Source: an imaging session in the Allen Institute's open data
# The picture on the screen sets a standing level of activity in the upper inhibitory cells of visual cortex

Inhibitory neurons are often described as averagers. They pool input from many excitatory neighbours, so they should all follow the overall strength of a stimulus and say little about what it is. In the primary visual cortex of this mouse, nearly every inhibitory cell told eight photographs apart. The deeper cells disagreed about which was best, so their average changed little. Those in the top 200 micrometres tended to agree, as cells sharing an input would. Half of them favoured the same photograph, and their joint signal ranged from 6% to 15% above baseline with the picture being shown.

The difference lay mostly in a standing level of activity, on which each flash of the picture made only a ripple. The level held through the half-second between flashes and collapsed whenever the mouse drank. It also seemed to carry a trace of one particular picture for almost twenty seconds after that picture had gone. A small, scattered group of inhibitory cells had preferences of its own and kept time with the flashes.

## The circuit and the experiment

Cortical inhibition comes from several families of cells. Parvalbumin cells inhibit the cell bodies of excitatory neurons, and somatostatin cells inhibit their dendrites. Cells containing vasoactive intestinal peptide (VIP) mainly inhibit somatostatin cells. Layer 1, just under the surface, has its own inhibitory cells, many marked by the gene NDNF. The mix changes with depth, and more activity in inhibitory cells need not mean more inhibition of excitatory ones.

In this four-month-old male mouse, all these families carried the calcium indicator jGCaMP8s. A two-photon microscope followed 412 active cells for an hour, about eleven times a second, in eight planes stacked beneath a patch of cortex 400 µm wide. I call the 259 cells at depths of 38–188 µm the upper cells, and the 153 at 236–296 µm the deep cells, a division suggested by their responses. Their families are unknown, so every assignment below is a guess. Activity is given as the percentage rise of fluorescence above baseline (ΔF/F), and differences as percentage points.

The mouse was in training on a change-detection task. One of eight natural pictures, here called A to H, flashed for a quarter of a second every three quarters of a second, with grey in between. Licking when the picture changed earned water, and licking early postponed the change.

This mouse was accurate but impatient. It caught 115 of 125 changes, yet it also licked at about one repeated flash in five, which aborted 83% of trials. Each series of one picture therefore lasted a long time, typically 23 seconds and once 140, and this brought slow processes into view. The mouse ran for 83% of the hour, typically at 33 cm/s, and braked to lick.

## Upper cells agree on a favourite picture

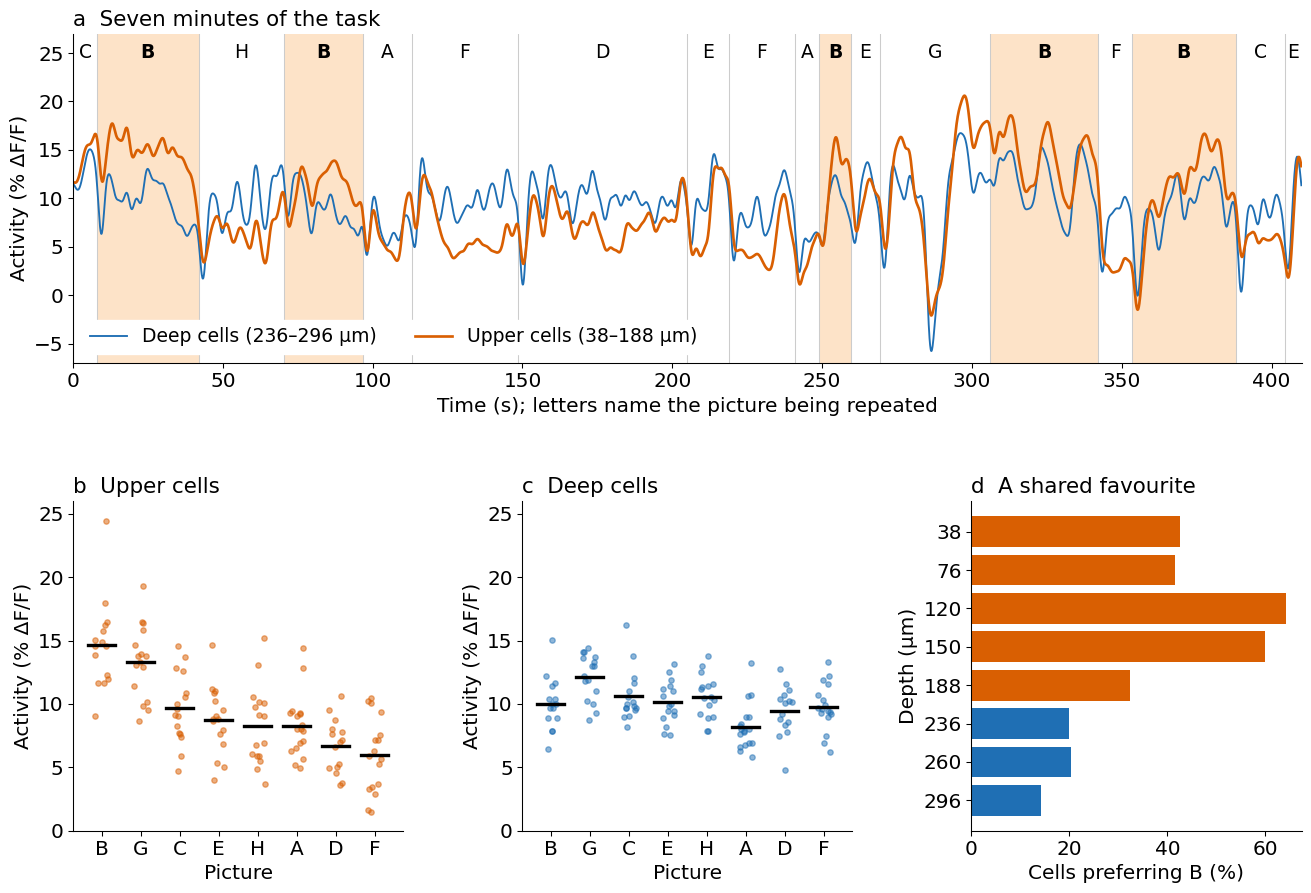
Almost every cell, 397 of 412, distinguished among the pictures. A typical cell's best and worst pictures lay 14 points apart in the upper group and 15 in the deep group. The deep figure is inflated because more background glow was subtracted there; treated alike, deep cells had two-thirds the range of upper cells. What changed most with depth was whether the cells agreed.

Picture B was the favourite of 49% of upper cells, reaching 64% at 120 µm, but of only 18% of deep cells. The preferences of two upper cells correlated at 0.27 on average, and those of two deep cells at 0.04.

Deep preferences therefore largely cancelled, while upper preferences added up. While the mouse ran, the upper population stood at 14.7% during B, 13.3% during G and only 6.0% during F. The deep population stood at 10.0% for B and 9.8% for F, and stayed between 8.2% and 12.2% for all eight. In the figure, each dot is one series. The picture accounted for 51% of the variation between series in the upper population and 26% in the deep one, where chance would give 5%.

The gap between B and F barely changed after allowing for running speed, licking and time in the session, from 8.7 points to 8.4. It belonged to the cell bodies, whose uncorrected fluorescence differed by about 5% between the two pictures, against 1% in the surrounding mesh of fibres. Pupil size was not available, so a picture-specific effect on arousal remains possible.

A likely explanation is that upper cells share an input sensitive to some coarse property of the scene, such as contrast in the part that this patch of cortex sees. Other work shows that VIP cells favour weak contrast and are suppressed by strong contrast, whereas somatostatin cells have the complementary preference (Millman et al., 2020, eLife). The pictures themselves were not available, so I cannot say what distinguishes B.

## The level outlasts each flash, and preferences outlast the hour

Each repeated flash lifted the upper population by only 1 to 3 points, depending on the picture. The gap between B and F was several times larger: 9.0 points around the flash, and still 8.5 points in the last fifth of a second of grey.

The pattern across cells at the end of a single grey interval identified the current picture more than 99% of the time, in series set aside for testing, where chance is 12.5%. The upper cells' average level alone managed 29%. Deep cells did almost as well as the whole population, so their cancelling preferences still carried the information.

Calcium signals fade slowly, and some of this persistence must be that afterglow. It is probably not the whole story. Fresh calcium events, an indirect estimate of firing, were nearly twice as strong late in the grey after B as after F in upper cells. Across all cells, these events alone identified the picture 72% of the time. Continued firing is the likelier reading, although only electrical recording could settle it.

Preferences were also steady. A typical cell's profile across the eight pictures correlated at 0.89 between the two half-hours, the same as between two randomly mixed halves of the session. Hardly any cell reversed its profile, and 69% kept exactly the same favourite. B led in 45% of upper cells in the first half and 48% in the second. Patterns from the first twenty minutes identified pictures in the last twenty almost without error.

Such stability suggests that the preferences come from established connections. A signal that bridges the grey is what a circuit would need to compare one flash with the next, but nothing here shows that the mouse used it.

## One picture seems to leave a trace for almost twenty seconds

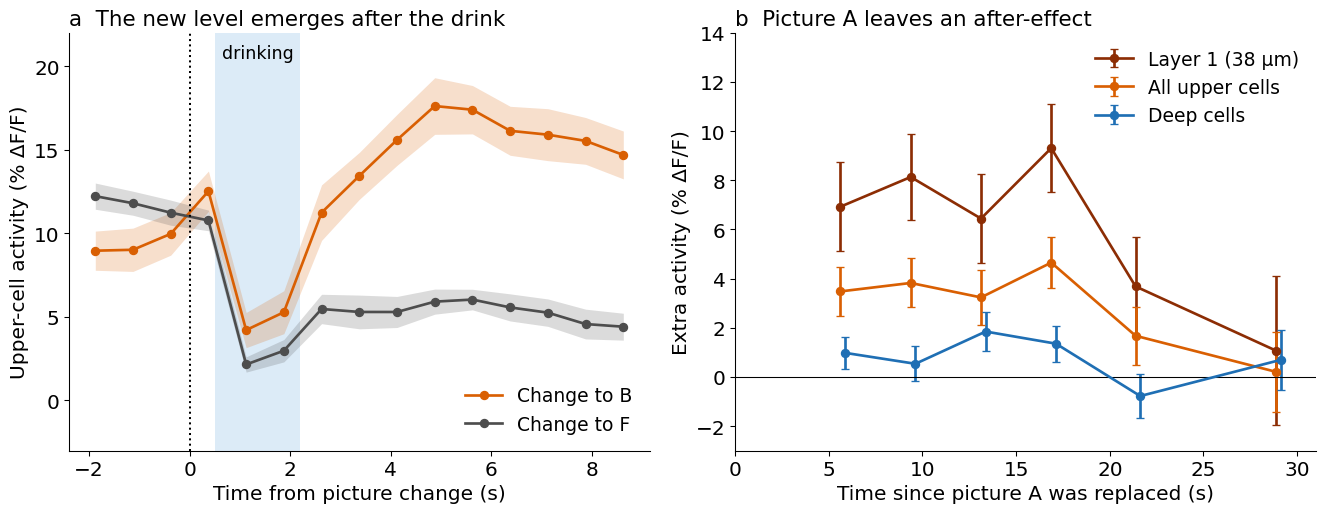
After a rewarded change, the upper cells took about five seconds to reach their new level. B and F were only about 3 points apart during the first three flashes, and 12 points apart by the seventh. Drinking may hold the level back: on six missed changes to G, upper cells jumped from 8% to 15% at once and stayed high. But changes in general excited these cells, and the B–F gap kept widening for over two seconds after drinking ended, so a slow build-up remains possible.

A slower effect was harder to explain away. When the previous picture had been A, upper cells were more active during whatever came next. Between 4 and 15 seconds after the change, the excess was 3.0 ± 0.8 points (mean and standard error), about a third of the gap between B and F. It reached 6.2 ± 1.5 points in layer 1, and was only 0.9 ± 0.5 in deep cells. It persisted through more than twenty flashes of the new picture and then weakened, although too few series lasted long enough to show when it ended.

This finding rests on 17 series, of which 14 showed an excess, and I had predicted neither the effect nor its timing. It was equally large in both halves of the session. It survived allowance for the current picture, running, licking and the length of the preceding wait. Shuffled histories produced so large an effect, for any of the eight pictures, in under 1% of tries.

Leftover calcium cannot explain it, because A itself drove the upper cells only modestly. Nor did cells generally respond less after their own preferred pictures, as simple fatigue would predict. One clue is that A was the weakest picture for the deep population. My guess is that a long spell of weak drive lets a shared input recover from adaptation, so that the next picture acts more strongly. Adaptation over seconds is known to differ among inhibitory families in this area (Heintz et al., 2022, Nature Communications).

## A third of the cells climb toward the next flash

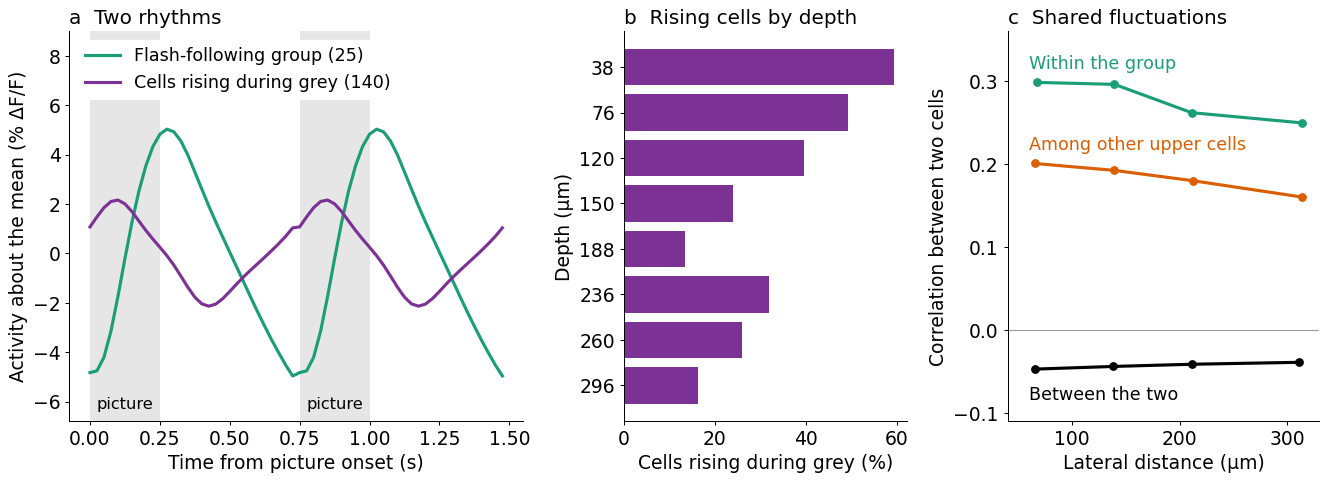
Repeated flashes excited 292 cells (71%). Deep cells swung somewhat more with each flash than upper cells, by 5.7 points against 4.5 with background glow treated alike. But 140 cells (34%) began rising during the grey, before the picture arrived. Their average cycle, drawn twice in the figure, was lowest about 0.4 seconds after one flash began and highest 0.1 seconds into the next. These cells were commonest at the surface, making up 59% at 38 µm and only 14% at 188 µm. The deep planes held 16–32%.

Outright suppression by the flash was rare. It appeared in 28 cells (7%), of which 25 also climbed during the grey. Only seven were clearly suppressed before the glow of the surrounding fibres was subtracted, so that count is uncertain. The climb did not depend on the subtraction.

The mouse had a rhythm too, slowing from 41 to 32 cm/s at each flash even when it did not lick. The climb kept about 70% of its size in cycles when the mouse did not speed up again. It did depend on behaviour, however, shrinking from about 2 points to 0.3 when the mouse stood still, usually licking. The climbing cells were also about 1.5 points more active just before flashes that drew a premature lick, after allowing for speed and time since the last lick. This link to the decision was slight: the whole population added little to what behaviour alone predicted.

In well-trained mice, VIP cells ramp up between familiar pictures and are suppressed when the picture appears (Garrett et al., 2020, eLife). Here a similar pattern was present during training and was most widespread in layer 1, which suggests that it extends beyond VIP cells. It could reflect expectation of the next flash or simply a rebound when the last one ends. No flashes were omitted or delayed, so the two cannot be separated.

## Twenty-five scattered cells keep their own company

With the effects of picture, running and licking set aside, the cells still fluctuated together. The average pair correlated at 0.11, and one common pattern held 15% of the remaining variation. Upper cells were more tightly bound to each other than deep cells were, at 0.18 against 0.08, though only once background glow was subtracted.

One group stood apart from this common pattern. Its edges were blurred: two separate halves of the data gave groups of 28 and 40 cells, which shared a core of 25 (6%). These lay in all eight planes, with 14 at depths of 76–120 µm. Pairs within the core correlated at 0.27, and still at 0.25 when more than 250 µm apart, too far for one cell seen twice. The two looser groups reached 0.25 and 0.14 in data not used to find them.

These cells also shared a way of responding. All 25 followed the flashes, swinging about twice as far as other cells and peaking just as the picture ended. None climbed during the grey, and only one favoured B. Picture A drove them weakly, to 4.7%, against 11–18% for the other pictures.

They also tracked how recently the picture had changed. In the 28 longest series, they fell from 17% at about three seconds to 13% at ten seconds and 10% at thirty. The other upper cells stayed at 10% at all three times. The early boost appeared after missed changes too, so it did not require water.

When the group rose, the other upper cells tended to fall, with a correlation of −0.18 between the two averages and −0.27 for layer 1. This opposition is less secure than the group itself. It was nearly absent in one half of the data and turned slightly positive if background glow was left in.

My guess is that these are somatostatin cells, which are known to oppose VIP cells (Millman et al., 2020) and, in auditory cortex, to control the sensory responses of NDNF cells (Abs et al., 2018, Neuron). Inhibitory cells of the same molecular type do tend to fluctuate together (Bugeon et al., 2022, Nature). The group cannot by itself explain the standing level, however. Its picture preferences were unrelated to those of the upper population, not their mirror image, and it was not quieter in the aftermath of A.

## A change excites the network, and drinking quiets it

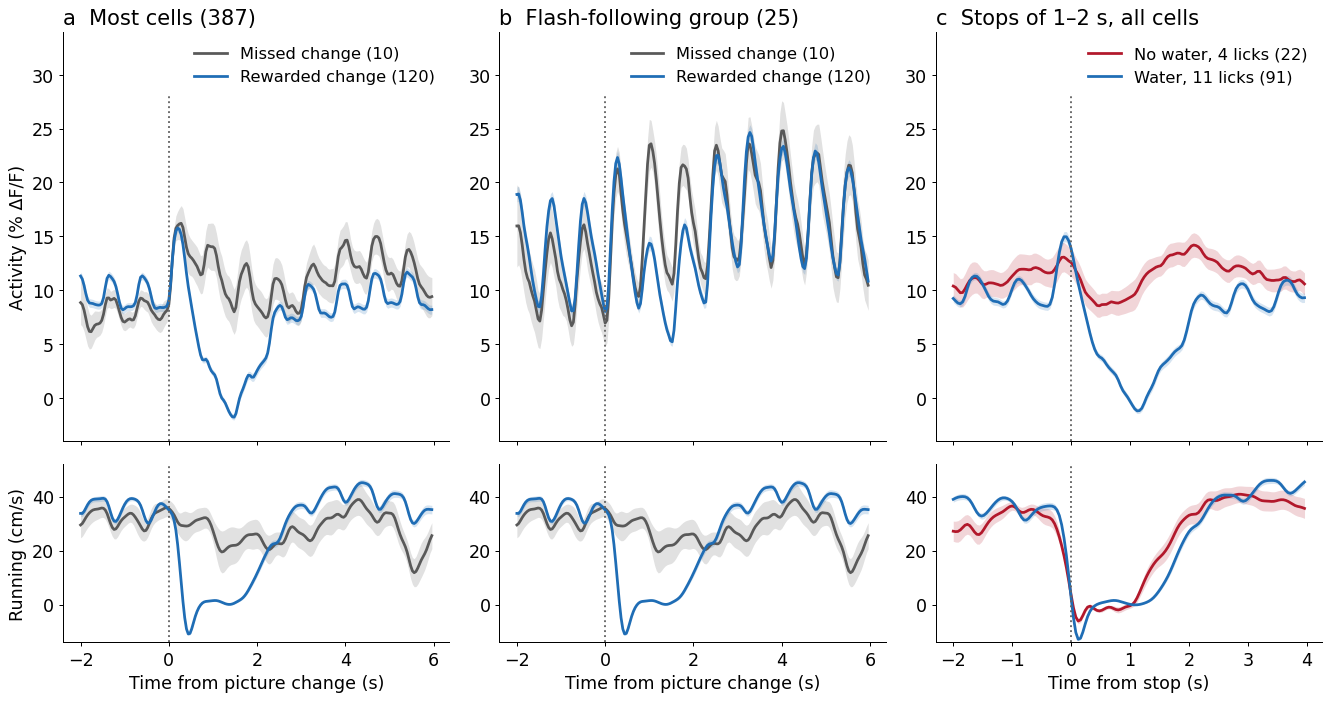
As is usual in this task, a new picture evoked a larger response than a repeat, 6.7 points against 2.5. It did so in 239 cells, and only one showed the reverse. The response was intact on the ten missed changes (7.7 points) and was not enlarged on repeats that drew a mistaken lick (2.5 points). It therefore reflected the stimulus more than the decision, probably because a new picture arrives through unadapted inputs.

Then the mouse drank, and the population fell from 9.7% to 2.0%, reaching its lowest point about 1.5 seconds after the change. Activity dropped in 340 cells (83%) and rose in only 12. The dip appeared at every depth and after 118 of 120 rewards, but not on average after misses. In the flash-following group, the boost from the new picture masked it. These cells stood at 11% during the drink, against 16% at the same moment after misses and 18% once running resumed.

Running is known to raise the activity of the main inhibitory families during visual stimulation (Pakan et al., 2016, eLife), so stopping is the obvious cause. Yet a brief stop was not enough. Among stops lasting one to two seconds, the 91 with water lowered activity by 8.2 points, and the 22 without water by only 2.2.

The difference seemed to follow the licking. Stops with water contained about eleven licks and dry stops about four, and among dry stops more licks went with a deeper dip (rank correlation about 0.6). Water was not required. In seven long pauses with continued licking, lasting 7–22 seconds and five of them dry, upper cells sat at about 1% where the picture would have predicted 10.6%. The flash-following group fell about as far as the rest. The mouse hardly ever stood still for long without licking, so prolonged stillness might do the same.

Part of the dip could be optical, since licking can move the brain, and faint structures with little detectable activity dimmed by about half as much. But cell bodies dimmed more than their surroundings, and fresh calcium events fell by 37%. One possible mechanism is that settling down to drink withdraws the arousal-related drive that sustains these cells during running. This contrasts with an auditory task in which reward activated most VIP cells across the cortex (Szadai et al., 2022, eLife). Here a brief reward signal could have been hidden between the response to the change and the dip.

## What this suggests

In this one mouse, the upper inhibitory cells behaved as a slow, shared system. The current picture set its level, the previous picture may have biased it, and stopping to drink lowered it, along with activity at every depth. Deep cells followed individual flashes somewhat more strongly and divided their preferences more evenly, and a small group marked how recently the scene had changed.

Layer 1 cells inhibit the dendritic tips where excitatory neurons receive feedback from other areas (Abs et al., 2018). If the levels seen here reach those dendrites, the weight given to feedback may differ from one scene to the next and shift at every drink. That is a conjecture. Excitatory cells were not recorded, and a single session cannot show whether training created these patterns or merely exposed them.

